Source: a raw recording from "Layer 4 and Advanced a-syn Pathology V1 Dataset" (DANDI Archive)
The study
Alpha-synuclein preformed fibrils, which seed Lewy-like aggregates, were injected into mouse primary visual cortex (V1), and neuronal calcium was imaged there in vivo, in layer 4 at 3-6 months and, in Thy1-jRGECO1a mice, at 11-13 months.

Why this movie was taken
It is one of many runs following activity at the late stage. Live Thy1-jRGECO1a mouse 1232, V1, 12 months after injection; the file does not say whether it got fibrils or was a control. The run is labelled DG, read as drifting gratings; stimulus times are not stored. Two-photon imaging of jRGECO1a, a red calcium indicator in excitatory neurons that brightens when they fire and does not label aggregates. Left: fluorescence, fixed contrast. Right: dF/F of the same field against each pixel's 30th percentile in the clip, 0% black to +39% white; fine speckle is noise, embossed edges are tissue motion. The clip is 150 frames, 0 to 59.6 s, about 0.4 s apart, each averaging 4 raw frames (10 Hz), from raw frames 599-1198 of 1500. Frames were rigidly aligned and smoothed in time and space, so brief events are blurred. Scale not recorded; the view may be rotated or mirrored.

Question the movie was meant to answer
Which parts of this field, if any, change in calcium signal during the run, when, and are changes isolated or shared?

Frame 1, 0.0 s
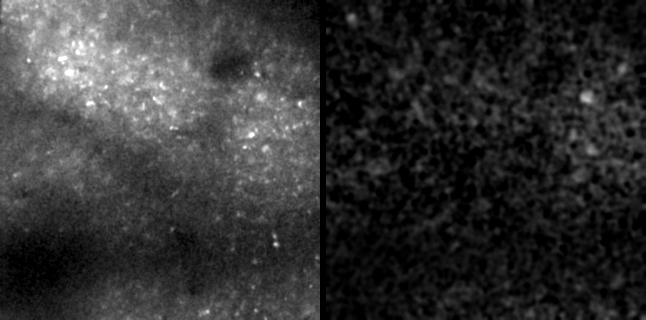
These are excitatory neurons of the visual cortex in a living mouse, where cell bodies sit in neuropil, a felt of dendrites, axons and synapses. When a neuron spikes, voltage-gated channels admit calcium, jRGECO1a binds it and brightens, and the signal then fades over hundreds of milliseconds or more as calcium is pumped out. Drifting gratings normally drive V1 cells tuned to their orientation and direction, so responses can be sparse, while inputs or arousal can raise neuropil more widely. The wider study asks whether alpha-synuclein pathology alters this activity; this mouse's treatment is unknown, and aggregates are not labelled.

At the start most of the field is close to its own baseline. One compact, rounded body is clearly raised, and a fainter one lies nearby; both coincide with rounded profiles in the fluorescence view, so they are probably active somata, with calcium already elevated. A few weaker spots and slightly lifted neuropil surround them. The dark gaps are probably vessels or their shadows. Many tiny bright puncta show no matching dF/F rise, so they are bright without being active now; in an aged Thy1-jRGECO1a brain they could be indicator accumulated in lysosomes, or lipofuscin.

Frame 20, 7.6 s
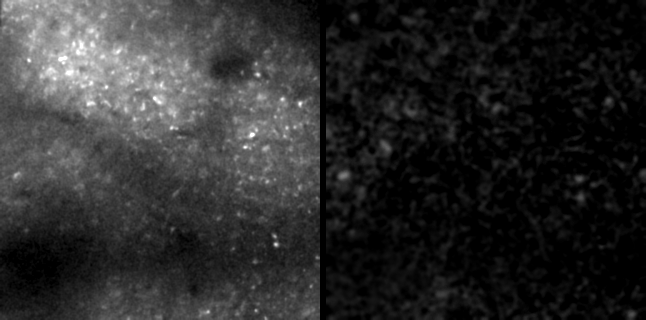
Calcium here rises in two ways: in isolated cells at different times, and in shared rises across the field. The two bodies raised at the start are lost by 0.4 s, and their rounded profiles fade in fluorescence too, as expected for somata clearing calcium after firing. A brief shared rise, with slight movement, fills 0.4-0.8 s, and one soma in the bright neuropil outlasts it to 1.2 s before the field goes quiet at 1.6-2.0 s.

A soma at the field's edge then leads from 2.4 s and stays strong to 3.6 s, while neuropil climbs from 2.8 s and nearly all of it is raised by 4.0 s, with several soma-sized spots above it. By 4.0 s the vessel-like gap and shadowed tissue have risen as much, in proportion, as bright neuropil, so stray or out-of-focus light probably adds to a shared volley of input. One central soma stays active at 4.8 s as the rise collapses. At 5.2-6.0 s the field is below baseline, yet the fixed bright puncta keep their contrast, which favours reduced neuropil signal over dimmer illumination or defocus. By 7.6 s a few different somata are modestly active, without a comparable shared rise.

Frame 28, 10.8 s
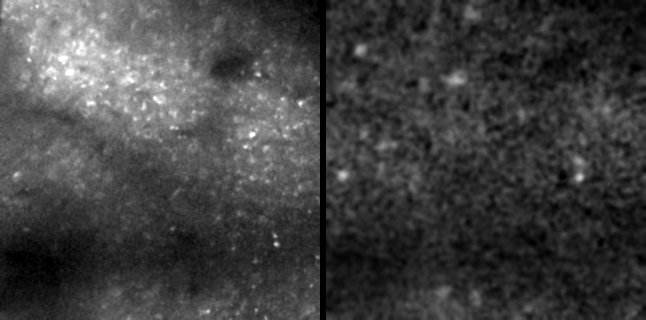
The network goes quiet and then becomes active together again, in a broad neuropil rise like the one at 2.8-4.4 s. The few somata active at 7.6 s fade by 8.8 s as calcium is cleared. A weak lift at 8.4 s is proportionally strongest in the dim shadowed tissue, so it probably adds little calcium. By 9.6 s the whole field is below baseline, but the fixed puncta keep their contrast, so reduced neuropil activity is a better explanation than defocus or dimmer illumination.

By 10.4 s the neuropil has risen broadly, and at 10.8 s it is higher still, with several compact somata standing above it. The lift is weaker in the vessel-like gap, which favours a tissue source, although the shadowed region rises about as much as bright neuropil. Some cells are repeat responders: a soma near the field's edge, and one member of the close pair on the opposite side, were also raised at 7.6 s. The other member of that pair is new, and the second cell active there at 7.6 s stays quiet, as do several others. Common input, from a grating or arousal, could recruit such a subset, but stimulus timing is unknown.

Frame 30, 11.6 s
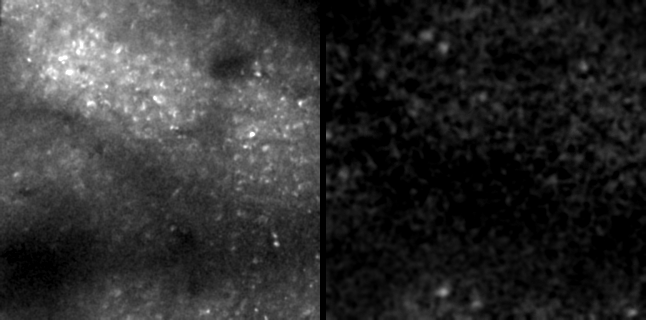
The shared activity ends within about 0.8 s, and the cells now active are mostly not those that stood out at its peak. The neuropil dims by 11.2 s and by 11.6 s much of it is back near baseline, probably because common input stopped and calcium was cleared. The fall is uneven: the neuropil through the middle drops furthest, by about 10% of its baseline signal, while the vessel-like gap, which had risen least, changes least. That argues against a uniform brightness change.

The soma at the field's edge, the close pair opposite and the cells in the bright neuropil all fade along with it. Two neighbouring bodies beyond the shadowed area, faint at 10.8 s, instead brighten by 11.2 s and stay raised as their surroundings fall. Two small bodies near the opposite border appear in succession, at 11.2 and 11.6 s. These look like individually timed responses, perhaps from differently tuned or later-driven cells.

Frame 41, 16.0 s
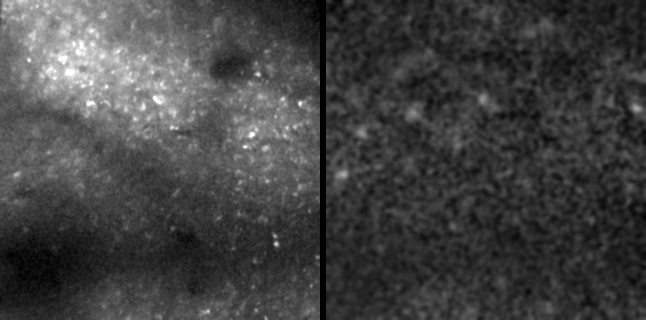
The network passes through two more shared rises, at 12.4 and 16.0 s, with a lull between them, while individual neurons keep their own timing. By 12.4 s the two bodies beyond the shadowed area have faded. One soma in the bright neuropil is strongly active then and fades by 13.2 s as calcium clears, while another, faint at first, brightens at 12.8 s before falling away by 13.6 s.

At 13.6-14.0 s nearly the whole field is below baseline, though less deeply than at 5.6 or 9.6 s, and one soma above the bright neuropil is faintly active through it. The fixed puncta keep their contrast, so low input probably quiets the neuropil.

One neuron's rise leads the recovery: faint at 14.4 s, it is clear by 14.8 s and still raised at 16.0 s, matching a bright ring-shaped soma and suggesting sustained or repeated firing. By 16.0 s several other somata join it above a broad lift. The shadowed region rises about twice as much, in proportion, as bright neuropil then, and evenly added light has now returned every 4 s since 0.4 s. Stray light, perhaps from the stimulus screen, or out-of-focus signal probably therefore adds to neuropil activity.

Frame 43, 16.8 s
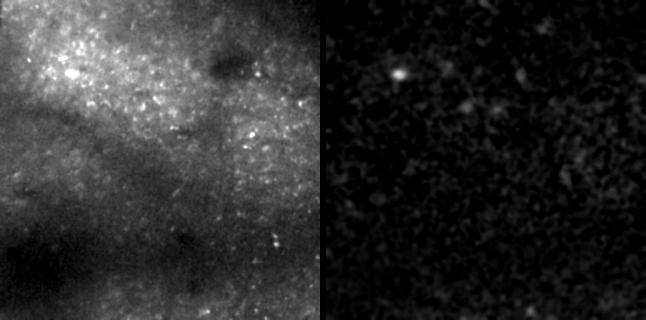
One neuron in the bright neuropil becomes strongly active on its own schedule while the shared signal collapses around it. Its soma, also raised at 1.2 and 12.8 s but not distinct at 16.0 s, is clear by 16.4 s and brighter still at 16.8 s, with the matching rounded body also brightening in the fluorescence view. Calcium is therefore probably still accumulating from a burst of spikes. A faint short extension from this body could be a proximal dendrite, or out-of-focus signal.

The somata raised at 16.0 s, including the ring-shaped one, mostly fade by 16.4 s, before the broad lift ends. Most of the field then drops to near baseline by 16.8 s, leaving a little signal in the neuropil beyond the vessel-like gap. The fall is largest in shadowed tissue, where the lift was proportionally strongest, so the evenly added light has probably ended along with a loss of neuropil input. Against this drop, two weaker bodies in the bright neuropil and one beside the gap stand out, probably separate cellular responses.

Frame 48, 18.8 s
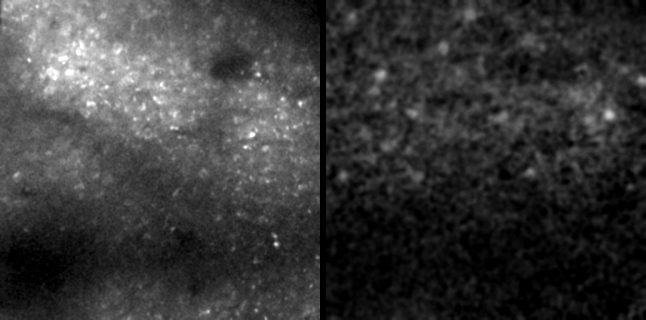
The network passes through its most complete lull so far, then recovers mainly as neuropil with a different set of somata. The neuron that was strongly active at 16.8 s is already fading by 17.2 s and is gone by 17.6 s, so its calcium was near its peak when last described and its burst was brief. From 17.2 to 18.0 s virtually the whole field lies below baseline, by about 8% at 17.6 s. The loss scales with local fluorescence and leaves the fixed puncta's contrast almost unchanged, as expected if neuropil quiets and not if illumination or focus fails.

One neuron at the margin of the bright neuropil ignores this drop: its soma appears at 17.6 s, strengthens at 18.0 s and weakens by 18.4 s, probably reflecting independent firing.

The neuropil rises from 18.4 to 18.8 s, strongest in a patch beyond the vessel-like gap, where one soma is brightest. The shadowed tissue barely rises, which supports shared synaptic input more strongly than the 16.0 s lift did. Several scattered somata join, including a close neighbour of the earlier burst cell.

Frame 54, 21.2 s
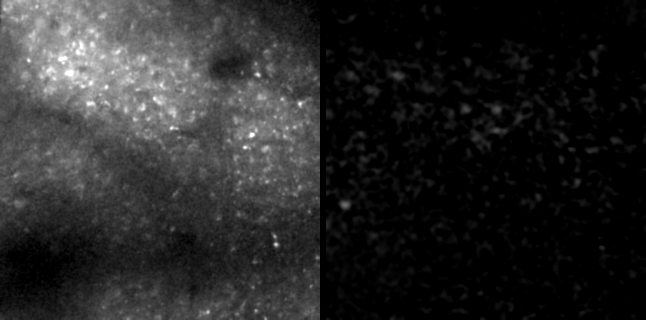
The neurons recruited in the last rise switch off in sequence, not together. The soma beyond the vessel-like gap, brightest at 18.8 s, weakens by 19.2 s and is lost by 19.6 s as the neuropil around it declines. Several somata in and around the bright neuropil instead strengthen at 19.2 s, and some hold to 19.6 s, probably through later or longer firing, before fading by about 20.0 s.

Neuropil stays moderately raised to 20.0 s. By 20.4 s an even lift reaches the shadowed tissue, with few distinct somata. Unlike the patterned rise at 18.8 s, it is proportionally largest in dim areas and comes on the same 4 s beat as the lift at 16.0 s, so evenly added light probably overlies the remaining neuropil signal.

By 21.2 s most of the field is back at or below baseline. One neuron near the shadowed tissue stands out, not distinct at 20.8 s and matching a faint rounded body, so it is probably firing independently.

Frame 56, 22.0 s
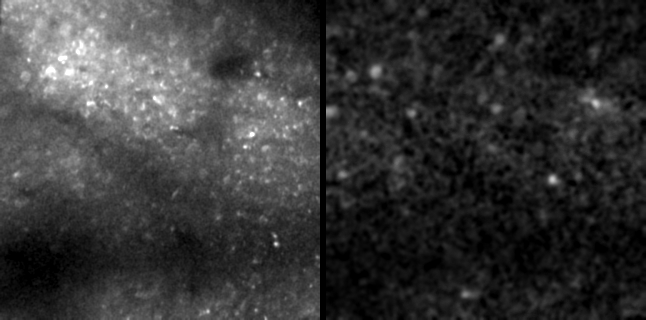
The network leaves its lull with a few neurons leading and a more widely scattered group following, as neuropil begins to rise. At 21.6 s most tissue is still near baseline, but one soma in the central neuropil, also active at 4.8 and 12.4 s, has strengthened and a small patch beyond the vessel-like gap is emerging. The neuron near the shadowed tissue holds its signal until then and is lost by 22.0 s, consistent with a brief, independent burst being cleared.

By 22.0 s that patch has a bright core with a diffuse surround, perhaps a soma with nearby dendrites or several active neighbours. Another soma on the same side of the field appears abruptly, and others stand out in the bright neuropil, where a rounded body also brightens in fluorescence. These compact rises are probably firing. The background lift scales with local fluorescence and is smaller in the gap and shadowed tissue, so common synaptic input explains it better than a change in illumination.

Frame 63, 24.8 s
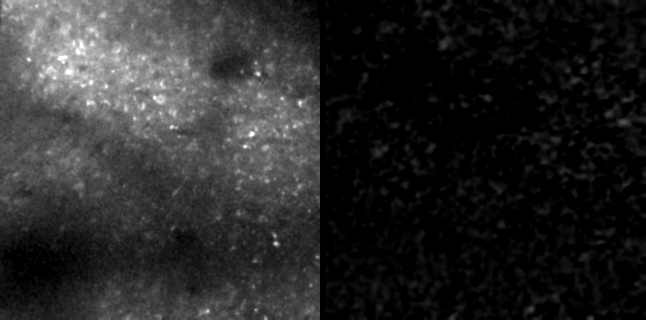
The scattered group recruited at 22.0 s peaks together at about 22.4 s, then empties cell by cell, so these neurons share an onset more than a duration. Neuropil rises with them at 22.4 s, in proportion to local fluorescence and with little evenly added light, which supports common synaptic input. The diffuse patch beyond the gap resolves from 22.4 s into two adjacent bodies, favouring active neighbours over one soma with dendrites. That pair outlasts the soma on the same side, which is already weaker at 22.8 s, and is still raised at 23.2 s.

A local area of central neuropil also stays lifted until 23.2 s, perhaps from dendrites and axons still receiving input. At 23.6 s two new somata stand out, a bright one at the border beyond the shadowed tissue and one above the bright neuropil. By 24.0 s another neuron in the bright neuropil has become active as these weaken; its signal falls at 24.4 s and is gone by 24.8 s. Neuropil is then at or below baseline, probably as input declines, after a last weak lift at 24.4 s that was greatest in dim tissue and so says little about firing.

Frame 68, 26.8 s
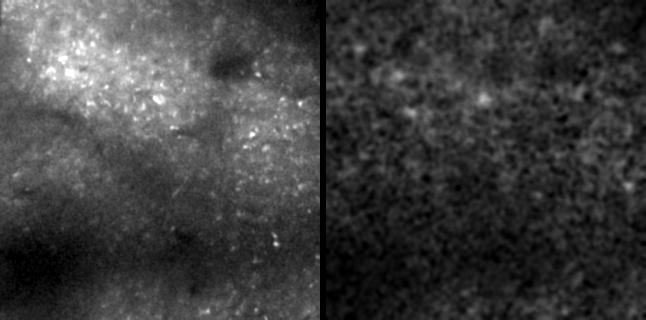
The network sinks into about a second of near-complete quiet, then restarts with neuropil rising before most distinct somata. From 25.2 to 26.0 s nearly all tissue, shadowed region included, lies below baseline, and no soma fires clearly through it, unlike the independent neuron in the 17.2-18.0 s lull. Weak synaptic drive probably accounts for this, since the fixed puncta again keep their contrast. Quiet spells have so far returned about every 4 s, which would fit a repeating stimulus cycle, although its times are not stored.

At 26.4 s a faint, fairly even lift returns, with one weak soma-sized patch in the bright neuropil. By 26.8 s the lift is stronger there and only about half as large in shadowed tissue, so returning common input becomes likelier. One rounded soma is brightest, the ring-shaped body that led at 14.8 s, and it also brightens in fluorescence, as does a neighbour of the early patch, which overtakes it. A few others join, including one near the field's edge. These neurons are probably just beginning to fire.

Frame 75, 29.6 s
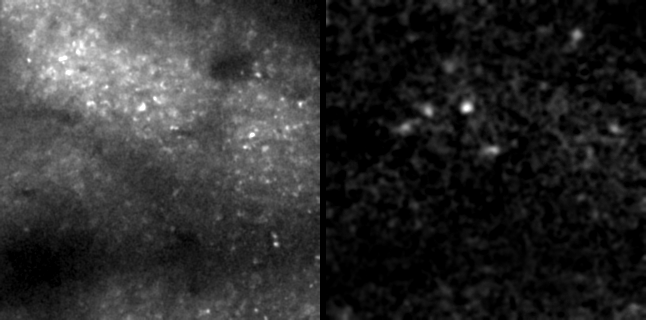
The network finishes its shared rise and collapses, yet several neurons then fire more distinctly than during the rise. The soma that led at 26.8 s strengthens at 27.2 s, weakens by 27.6 s and is lost by 28.0 s as calcium clears. A different soma in the bright neuropil peaks at 28.0 s. The background is highest at 28.0-28.4 s, but it is proportionally greatest in shadowed and other dim tissue and the fixed puncta blur slightly, so evenly added light and small movement overlie the neuropil signal. Neuropil beyond the vessel-like gap keeps some extra signal to 28.8 s.

By 28.8 s another neuron in the bright neuropil has become active. It brightens further at 29.2 s and stays strong at 29.6 s as most of the field falls towards baseline; its rounded body also brightens in fluorescence, probably through sustained or repeated firing. An elongated neighbouring signal fades by 29.2 s. At 29.6 s several scattered somata join, including the one that peaked at 28.0 s, suggesting shared drive to a subset without a neuropil volley.

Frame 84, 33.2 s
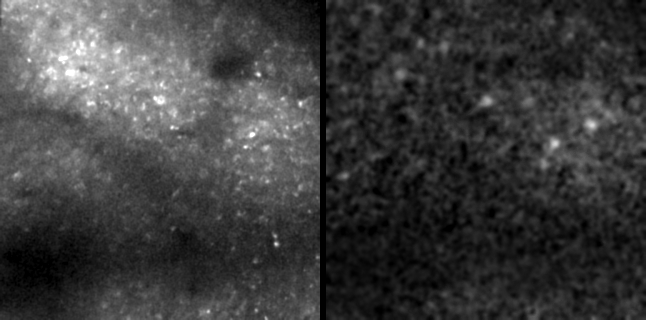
The network passes through its deepest lull yet, then restarts with neuropil and a different group of neurons. The strongly active neuron in the bright neuropil is still raised at 30.4 s, after most of its companions have faded, but is almost gone by 30.8 s as its calcium clears. By 31.2 s virtually every part of the field is about 10% below baseline. The loss scales with local fluorescence, and the fixed puncta lose only about a third as much contrast, so quiet neuropil probably dominates with at most a small focus change. The vessel-like gap and shadowed tissue may dim because they carry scattered or out-of-focus neuropil light.

An even lift at 32.4 s, greatest in dim tissue, is probably added light. Two somata beyond the gap are faint at 32.8 s and clear by 33.2 s, when the neuropil around them is also highest and the shadowed tissue lags. This local pattern favours shared input. A neuron in the bright neuropil joins them, its body brighter in fluorescence; it is the ring-shaped soma active at 26.8 s, and its short tail may be a proximal dendrite.

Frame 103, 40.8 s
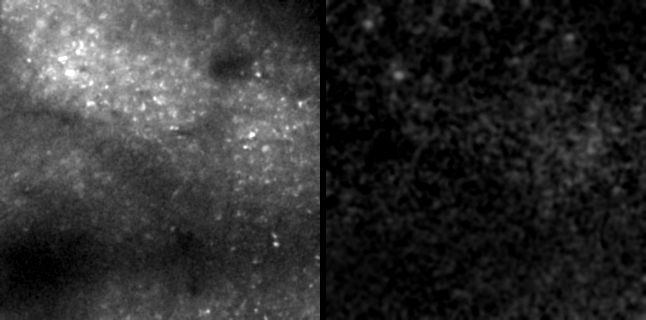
The tissue beyond the vessel-like gap stays active as its participating neurons change, then a later shared rise recruits cells elsewhere. By 34.4 s the three somata clear at 33.2 s have faded. Several others on that side stand out in locally raised neuropil while other tissue declines, favouring regional synaptic input over a focus change. At 35.6 s one soma beside an earlier close pair remains prominent, its rounded body brighter in fluorescence; it coincides with the soma active at 0.0 s. Activity then thins to a weak, even lift at 36.0-36.4 s.

From 37.2 s neuropil beyond the gap rises again, with a strong soma in the outer bright neuropil and a close pair at its margin. By 38.4 s a neighbour has overtaken that soma, and two cells fire near the opposite border. The neighbour is lost by 39.6 s, when the neuron that peaked at 28.0 s is strongest. Neuropil is then broadly raised, and at 40.0 s the dim tissue rises most, so evenly added light joins the common input.

At 40.8 s most tissue is nearing baseline. Weak neuropil signal persists beyond the gap, and two of the faint somata, one also raised at 33.2 s and one at 35.6 s, are probably repeat responders.

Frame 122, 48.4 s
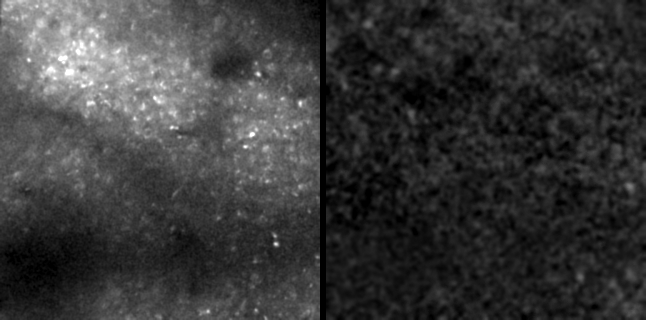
The network alternates between near-complete lulls and a regional neuropil rise, while a few neurons keep their own timing. At 42.0 s virtually all tissue is below baseline, in proportion to its own fluorescence and with the fixed puncta unchanged, so a loss of input is likelier than a focus or brightness change. By 43.2 s neuropil is raised most beyond the vessel-like gap, with a few soma-sized spots, and the gap and shadowed tissue lag, again favouring regional synaptic drive.

By 44.8 s that pattern has flattened under evenly added light, but one neuron at the field's edge on that side is strongly active. It is barely visible in the 46.0 s lull, is indistinct at 47.2 s and returns at 48.4 s, probably a second bout of firing.

At 46.0 s a soma in the bright neuropil, also active at 24.0 s, stands out alone with a short possible dendrite. It is replaced at 47.2 s by a stronger neighbour, whose body brightens in fluorescence, and by scattered cells, including two adjacent bodies beyond the gap and one near the opposite border that is strongest at 47.6 s. By 48.4 s most have faded as calcium clears, under a weak, even lift that says little about firing.

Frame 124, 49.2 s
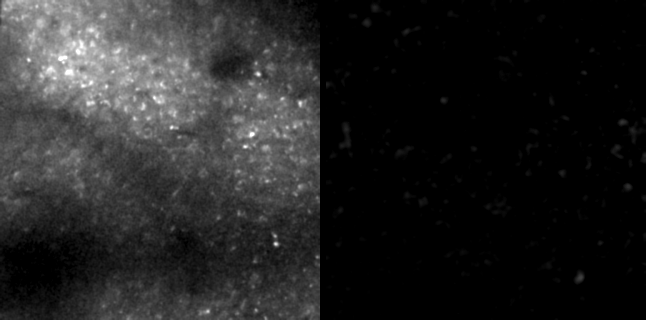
The network falls into another field-wide lull, but two neurons fire through it with different timing. The neuron at the field's edge peaks at 48.8 s as tissue around it is already dimming, then weakens by 49.2 s. This extends the probable second bout of firing, with calcium now being cleared. A second soma, farther from the vessel-like gap on the same side, was active at 47.2-48.0 s and had declined by 48.8 s; at 49.2 s it strengthens again and is the clearest signal. Because it recovers against the falling background, renewed independent firing is likely.

The weak, even lift thins at 48.8 s, and by 49.2 s the field is below baseline, shadowed tissue included. The fixed puncta keep their contrast as the field dims, so loss of evenly added light and of synaptic input together explain this better than a focus change. Tissue beyond the gap keeps a few weak patches, including a soma-sized one near the edge neuron that is clearest at 48.8 s. That fits the regional drive seen earlier, though these remnants are too faint to assign to individual cells.

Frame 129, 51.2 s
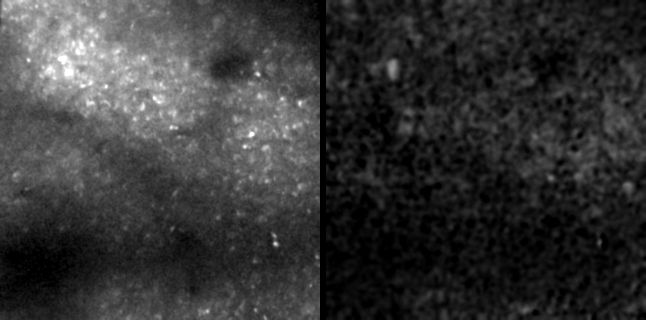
The network reaches a near-silent floor, then restarts with a few neurons leading a regional neuropil rise. At 49.6 s almost the only raised signal is the soma farther from the vessel-like gap. It holds to 50.0 s and is lost by 50.4 s, as expected for an independent burst whose calcium is then cleared.

Two somata in and beside the bright neuropil, faint at 50.0 s, are clearer at 50.4 s and decline by 51.2 s. A different neuron there emerges at 50.8 s and is the strongest signal at 51.2 s, its body also brighter in fluorescence, so its calcium is probably still accumulating.

The background rises abruptly at 50.4 s, and an embossed edge at the paired bright puncta suggests slight movement contributes. By 51.2 s, however, neuropil is raised most beyond the gap while the gap and shadowed tissue lag, favouring regional synaptic drive again. The field-edge neuron, indistinct at 49.6 s, reappears by 51.2 s, probably beginning a third bout.

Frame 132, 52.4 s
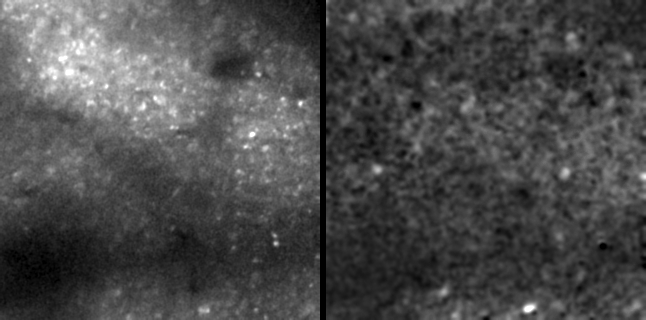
The regional rise beyond the vessel-like gap spreads into a field-wide one, while the neurons standing above it change. At 51.6 s the raised neuropil is still strongest beyond the gap and shadowed tissue is low, as expected for regional synaptic drive. By 52.4 s the lift has reached the shadowed tissue too. Evenly added light has probably returned, as at 48.0 s, and slight movement adds to it, since the paired puncta develop a sharp dark edge from 52.0 s and fixed structures blur a little.

The leading soma in the bright neuropil weakens by 51.6 s and is lost by 52.0 s, so its calcium was near its peak when last described. The field-edge neuron strengthens at 51.6 s, supporting a third bout, then disappears by 52.0 s.

Two widely separated somata, one beyond the gap and one near the opposite border, are faint at 52.0 s and clear at 52.4 s, probably through new firing. The brightest signal, at another border, overlies a body that also brightened at 23.6 and 38.4 s. It is therefore probably a neuron firing again, although movement may exaggerate it.

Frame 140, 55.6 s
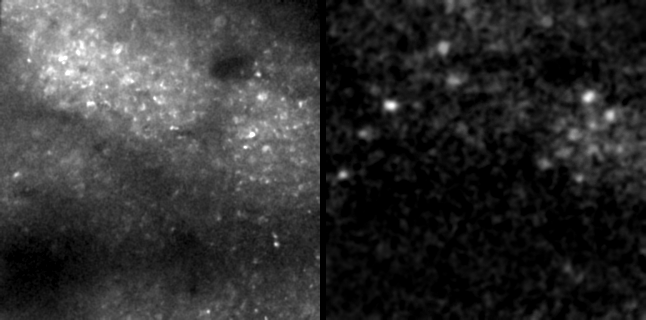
The network reaches its most widespread neural activity so far, then contracts to a regional rise beyond the vessel-like gap. The added light and movement of 52.4 s subside, with the dark edge at the paired puncta gone by 53.6 s. Neuropil then rises again at 54.4-54.8 s, by about 12% in proportion to local fluorescence and with no evenly added light, and more somata stand out than in any earlier rise. Strong common input is therefore the likeliest cause.

The field-edge neuron is strongly active from 54.0 to 55.2 s, a fourth bout, and the soma that fired through the 49.2 s lull returns from 53.2 to 55.2 s. One soma near the opposite border is clear from 53.6 s and persists to 55.6 s. In the bright neuropil, two neighbouring somata emerge at 54.0 s. One, also active at 24.0 and 46.0 s, surges by 54.4 s, stays strong at 55.2 s and weakens by 55.6 s. Its thin extension appears only with the strong soma signal, suggesting calcium in a proximal dendrite.

Beyond the gap, the soma active at 35.6 s strengthens from 54.4 to 55.2 s and a neighbour is clearest at 55.6 s. Surrounding neuropil stays raised as other tissue falls, again favouring regional synaptic drive.

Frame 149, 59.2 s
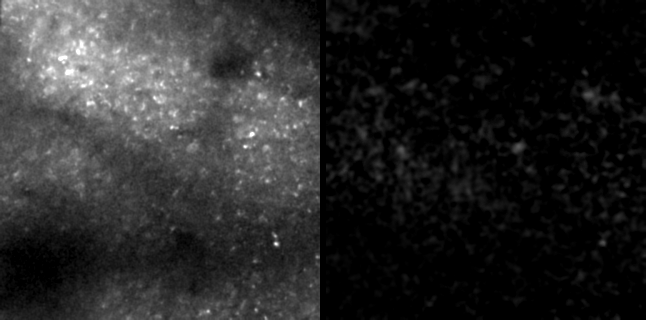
The network loses its regional activity beyond the vessel-like gap within about a second, sinks into another near-silent lull, and only weakly restarts. The soma closest to the gap fades sharply by 56.0 s while its neighbour stays raised; both are lost by 56.8 s, as are the cells in and around the bright neuropil, consistent with firing that stops at different times before calcium is cleared. A weak, even lift, greatest in shadowed tissue, peaks at 56.4 s, then nearly everything is below baseline from 57.2 to 58.8 s. The fixed puncta keep their contrast, so reduced input probably explains this lull.

The clearest signal in the lull, at 57.6-58.0 s, is the same soma that fired through the one at 49.2 s, so this neuron is repeatedly active while its neighbours are quiet. One rounded soma between the bright neuropil and the tissue beyond the gap is just detectable then and clearest at 59.2 s, probably through weak, independent firing. Neuropil is then slightly raised, mostly between the bright and shadowed regions, and faintly near the soma that faded first. This could be returning input to a different area, but the rise is still only one or two per cent.

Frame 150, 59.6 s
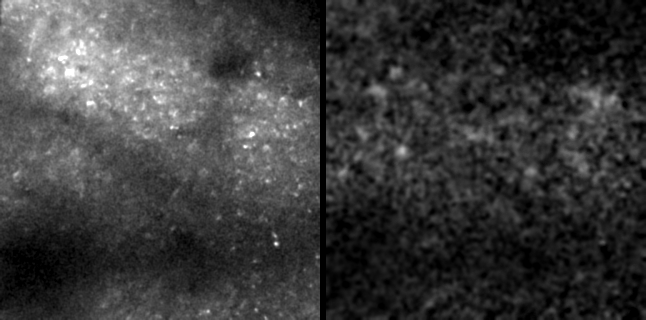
The network restarts more fully as the clip ends, with neuropil rising over much of the field and active neurons changing again. The soma that persisted through the lull is lost by 59.6 s, and its rounded body also fades in fluorescence, consistent with a brief, independent burst being cleared. Another soma, between the bright and shadowed regions and faint at 59.2 s, is now clearer. A body within the bright neuropil newly stands out and brightens in fluorescence too, so both are probably firing.

Neuropil is raised most in a patch beyond the vessel-like gap, with nearly as much through the bright and middle regions, while the gap rises about half as much and shadowed tissue slightly less than its surroundings. The lift scales with local fluorescence and has no evenly added part, which makes returning synaptic input likelier than at 59.2 s. The clip ends before the rise can be seen to peak or fade, and its trigger remains unknown.

